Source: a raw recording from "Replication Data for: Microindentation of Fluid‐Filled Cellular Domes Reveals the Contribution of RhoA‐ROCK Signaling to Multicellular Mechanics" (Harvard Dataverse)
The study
The authors indent fluid-filled domes, places where a cultured cell monolayer lifts off the dish, with a micro-tensiometer to test the role of RhoA-ROCK signalling in multicellular mechanics.

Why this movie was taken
It belongs to a confocal permeability assay with 4 kDa dextran. The same nine fields were recorded twice at '0hr' and twice at '2hr' of Rho activation, with no untreated time-matched control. This is field 8, second '0hr' recording, begun 12 min after the first began. It is taken as baseline; whether activator had just been added is not recorded. Live monolayer, top view; cell type and species are not stated (iPSC-derived choroid-plexus-like epithelium is inferred from a lab sheet). Grey is 488 nm-excited fluorescence, inferred to be dextran; darker areas would then hold less dye in the optical section. There is no recorded cell label, domes are not annotated, and the bright specks are unidentified. One confocal plane, 4x/0.2 NA, 3.04 µm/pixel, field 3.1 mm wide; 4 frames, 78 s apart, 0 to 234 s. Dextran and drug addition times are not recorded, and no stimulus is recorded during the movie. Contrast is fixed and linear, set per movie, with the brightest specks clipped; a very weak 561 nm channel is omitted.

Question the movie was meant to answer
How is the dextran signal distributed across this field at baseline, and does it change over about 4 min?

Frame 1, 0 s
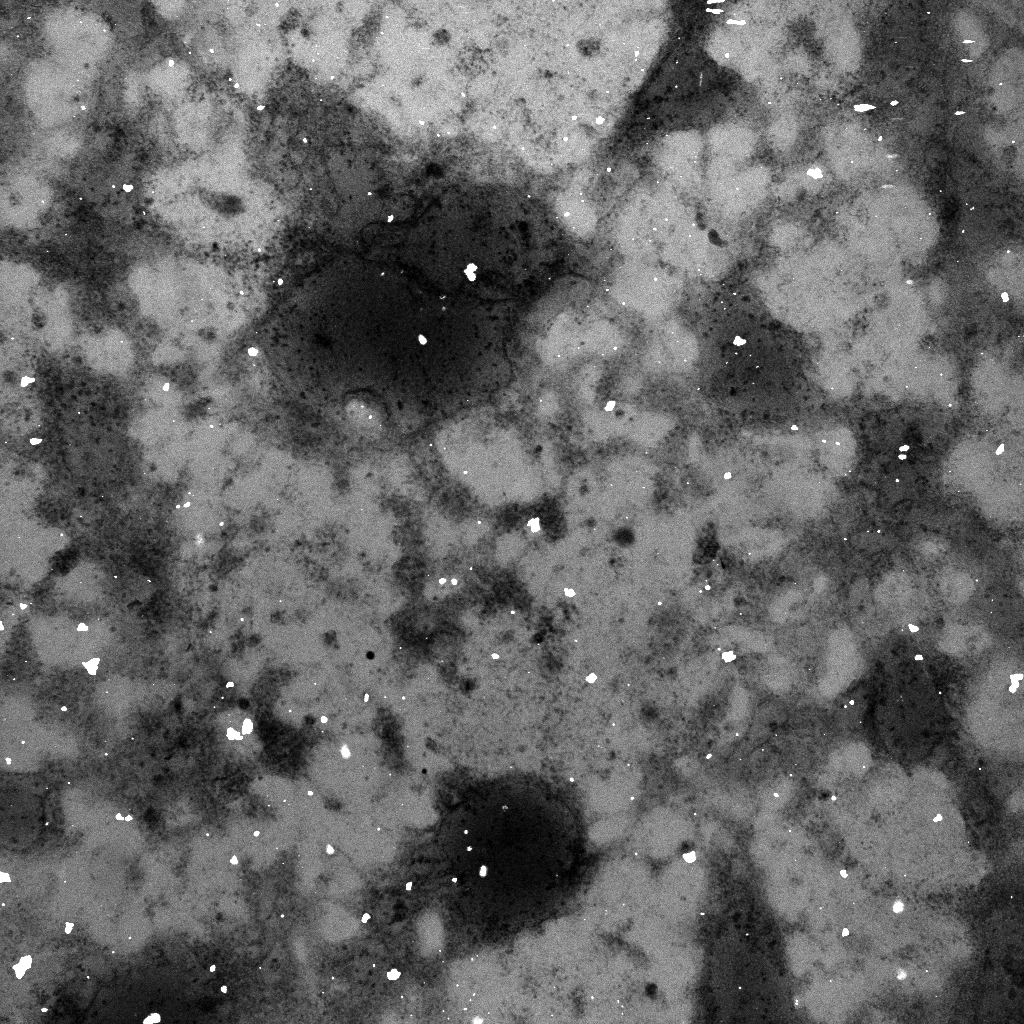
This is a live cultured epithelial monolayer, probably choroid-plexus-like, which divides the fluid above it from the fluid beneath. In epithelia generally, cells transport ions and water follows; tight junctions limit backflow, so fluid trapped under the sheet can lift it into domes. RhoA-ROCK signalling drives actomyosin contraction, which can tense the sheet and, when strong, loosen junctions. Dextran of 4 kDa is small enough to report such leakage between cells, so the assay asks where dye is admitted or excluded.

At this nominal baseline, the sheet and its fluid spaces divide the presumed dextran very unevenly. Lobed, fairly uniform dye-rich patches are separated by mottled, dye-poor tracts, where cells probably displace dye from the optical section. Two broad dark regions, roughly 0.5 to 0.8 mm across, deepen smoothly toward their interiors, as expected if the section cuts through sealed domes whose fluid excludes dye. Raised or thickened cell masses could look similar, and the thin, winding dark lines across the larger region may be folds or cell ridges. At this magnification individual junctions are not resolved, and one plane cannot show whether the bright patches lie above or below the sheet. Leakage can be judged only from change over time.

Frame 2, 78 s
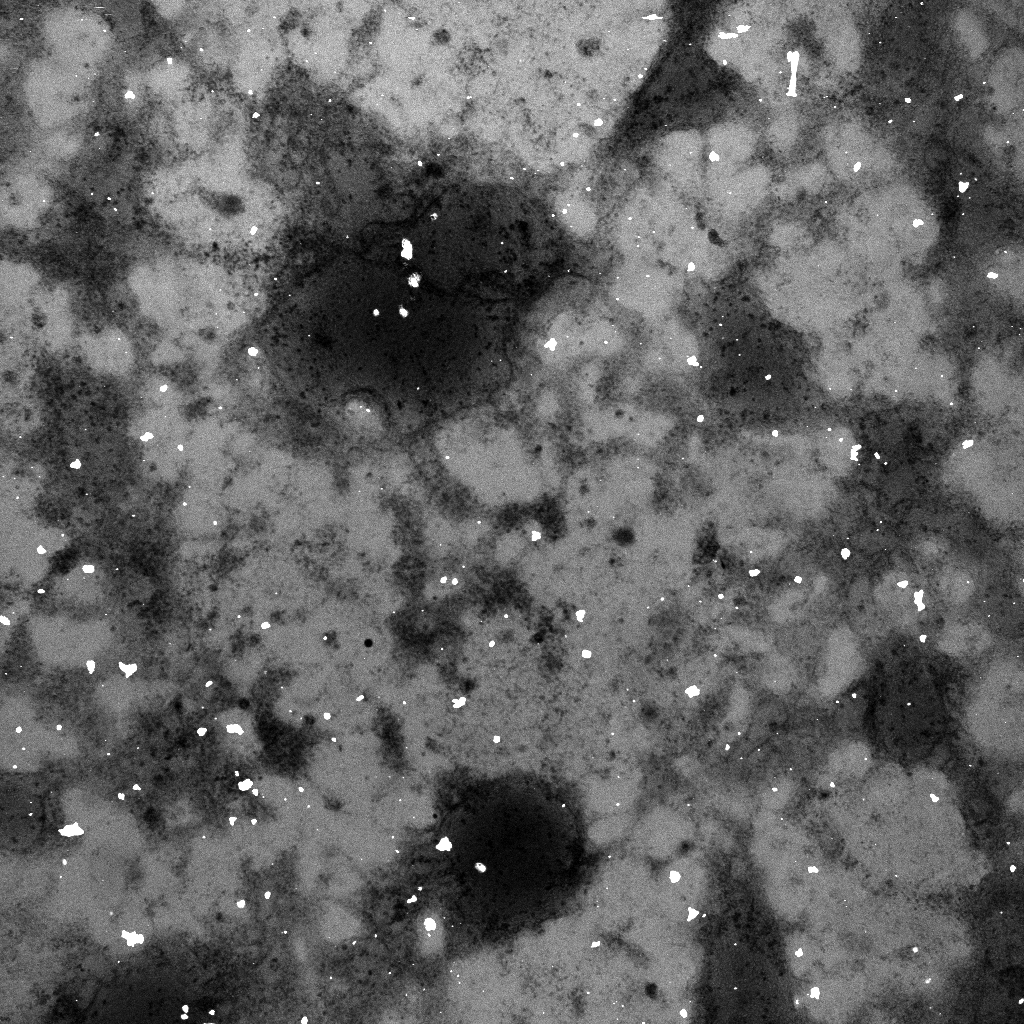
The tissue architecture holds steady: over 78 s the dye-rich patches, mottled cell tracts and both suspected domes keep their outlines, with no filling of the dark interiors. Signal falls about 4% almost everywhere, domes included. Other fields of this run dim by 2 to 3% over the same step, so focus or illumination is a likelier cause than dye leaving. In free fluid, 4 kDa dextran would typically spread 100 µm or more in this time, so the persistent sharp patch edges are probably not leftover mixing gradients. They fit dye displaced by cell volume or held back by a sealed sheet; slow leakage could escape notice.

The fluid itself is moving. Most bright specks have changed position, while a few, such as a close pair near the centre, stay put and are probably stuck to the sheet. A round, dye-excluding body about 22 µm across drifts some 37 µm within a dye-rich patch whose borders do not move. It is far blacker than either dome, so a dense droplet or debris is as likely as a detached cell. A smaller one, probably the same body in both frames, travels about 140 µm in roughly the opposite direction and stops at the rim of the smaller dome. These paths suggest uneven local flow in liquid beside the tissue, on an unknown side of the sheet.

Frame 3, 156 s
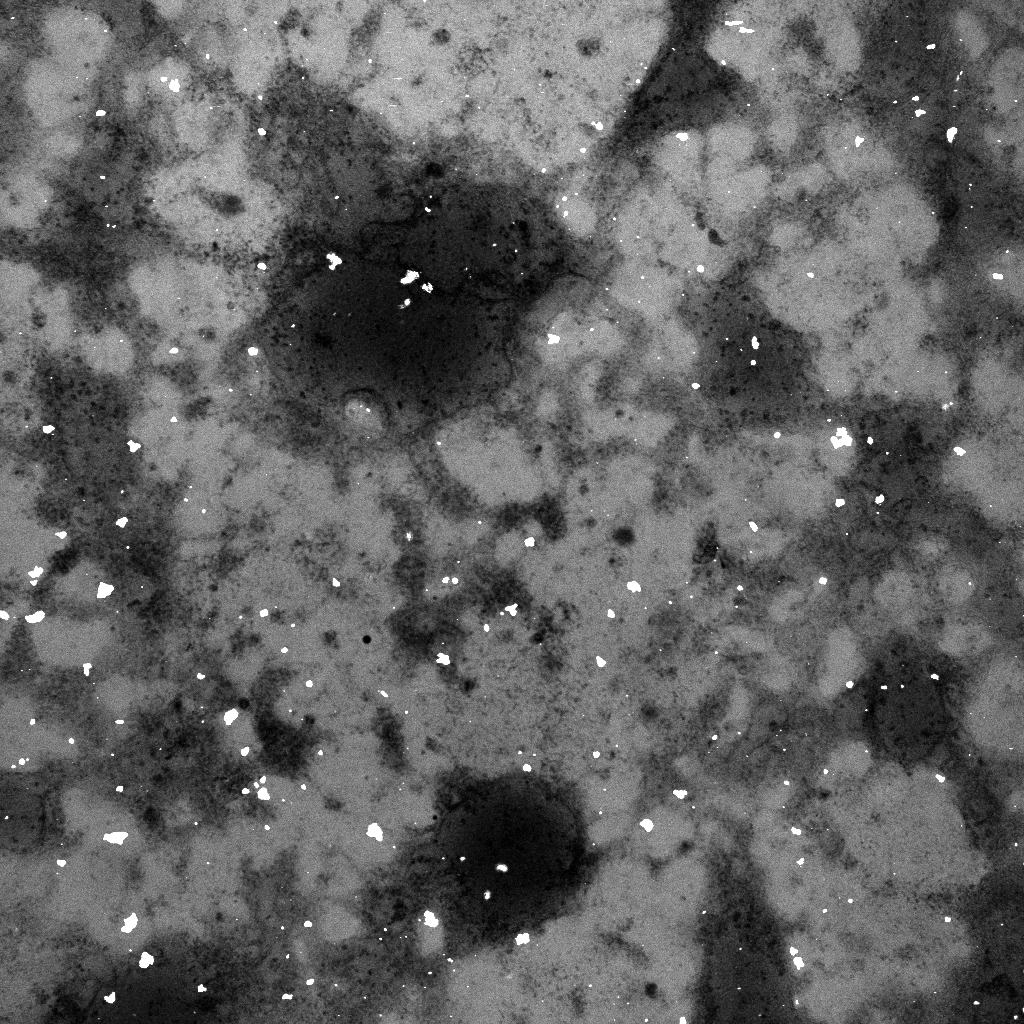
The dye pattern persists through a second interval: the dye-rich patches, cell tracts and both suspected domes keep their borders, and neither dome brightens at its rim or core. Over the 156 s recorded so far, 4 kDa dextran would typically spread 200 to 300 µm in open fluid, about the radius of the smaller dome, so a fresh gradient across an open path should have softened its edge, yet that edge is as steep as at the start. Either tight junctions are holding dye back, or cell volume simply displaces it; slow leakage remains possible.

The fluid keeps moving over this stable tissue. Specks rearrange even across both dark regions, which shows particles there are mobile but not that they are inside domes, since bright particles above the sheet could show through. The central pair again stays put, supporting attachment. The larger round, dye-excluding body shifts only about 12 µm, and the smaller one stays within about 6 µm of where it stopped at the smaller dome's rim. Local flow has probably slackened around the first, while the second may be lodged against the raised edge.

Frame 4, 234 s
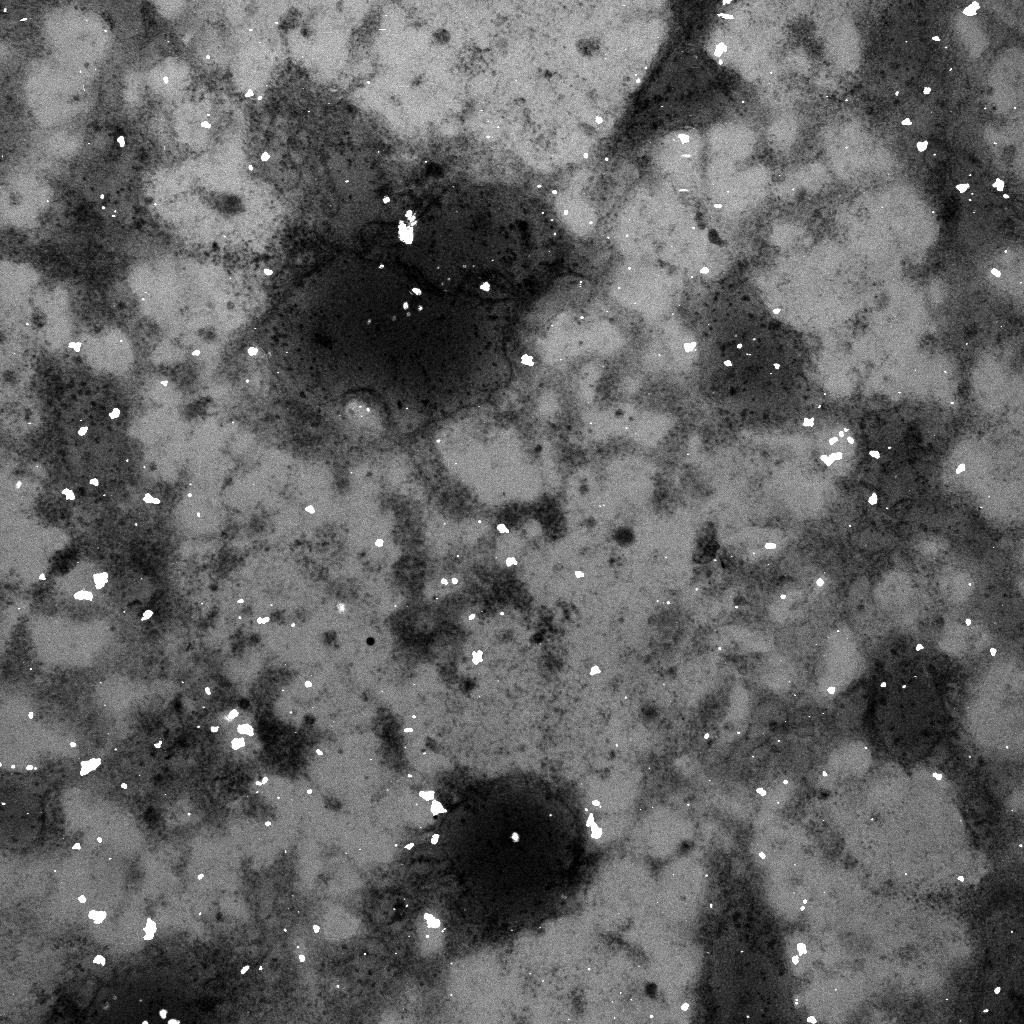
The monolayer ends the recording with its dye compartments essentially unchanged: patches, cell tracts and both suspected domes keep their outlines and shading. The clearest case is a dye-rich pocket about 100 µm wide at the edge of the larger dark region. It stays bright behind its thin dark rim and does not visibly spill into the darkness beside it. Two small specks inside it hold still over this interval, although the brighter one lay about 20 µm away at the start, so the pocket may contain fluid. Over 234 s, 4 kDa dextran would typically spread 250 to 350 µm in open fluid, so a cell layer probably separates the two, or dense tissue displaces the dye.

Most specks again rearrange, while the central pair stays put, the larger round body shifts about 13 µm on a new heading, and the smaller one remains at the smaller dome's rim. Specks have also become more plentiful, from about 230 to 260, with half as much area again. Particles may be settling or clumping in the section, which says nothing about the junctions. The steady, uneven dye fits sealed junctions but also dye already at steady state around cell volume. Slow leakage remains untested, and no response to Rho activation can be read here.

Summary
A live epithelial sheet, probably choroid-plexus-like, separates the fluid above it from the fluid below. In such epithelia generally, ion transport draws water across the sheet, tight junctions limit backflow, and trapped fluid can raise domes. RhoA-ROCK contractility tenses the sheet and, when strong, can loosen junctions (PMC7278945). Presumed 4 kDa dextran marks where dye-containing fluid lies in one optical section.

At 0 s the dye was already unevenly distributed: lobed dye-rich patches, mottled dye-poor tracts where cells probably displace dye, and two broad dark regions that may be domes. At 78, 156 and 234 s these compartments kept their outlines and shading, while most bright specks changed position between frames and grew more plentiful. A round dye-excluding body moved about 37 µm by 78 s, then 12 to 13 µm per interval. A smaller one moved about 140 µm to the rim of the smaller dark region by 78 s and stayed. The fluid was therefore mobile over stable tissue. Sealed junctions could maintain this pattern, but so could dye already at steady state around cell volume.

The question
The movie answers the question partly. The 0 s frame shows the distribution clearly: dye-rich patches, intermediate mottled tracts, and two suspected domes that darken toward their interiors, to roughly a fifth of the patch signal. Comparing it with 78, 156 and 234 s shows no filling, emptying or border movement over about 4 min. Overall signal fell about 4% by 78 s and then levelled; the brightest patch lost nearly 8% by 234 s. Two other fields of the same run ended 3% lower and 4% higher, so focus or illumination drift is likely, though a small local dye change cannot be excluded.

It does not give permeability. The dye's addition time, the height of the section and the dome positions are unknown, so a dark area may be sealed fluid, raised tissue or dense cells, and its residual signal may be dye or out-of-focus light. With activator timing also unrecorded, no Rho effect can be read.

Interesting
1. A dye-rich pocket about 100 µm wide keeps its brightness, apart from the general dimming, behind a thin dark rim beside the larger dark region. It could be a small dye-filled dome, a cyst or a fold open to the bath. Its persistence is clear, its identity uncertain. A z-stack with membrane and ZO-1 labels, then bleaching the pocket and watching for recovery, would show whether it is closed.

2. Thin, winding dark lines cross the larger suspected dome and stay in place. They could be folds, cell ridges or contractile cables; I favour folds, with low confidence. F-actin and phospho-myosin labelling, and ROCK inhibition, could separate these.

3. Two dye-excluding bodies move in roughly opposite directions by 78 s, and one stops at the smaller dome's rim. Uneven flow, perhaps from stage moves, recent fluid handling or cilia, could carry them, and a raised edge could catch the second; confidence is low. Specks are no denser over the two dark regions than elsewhere, so I see no trapping there. Faster z-resolved tracking, with tracer beads on one side only and ciliary beating blocked, would test this.

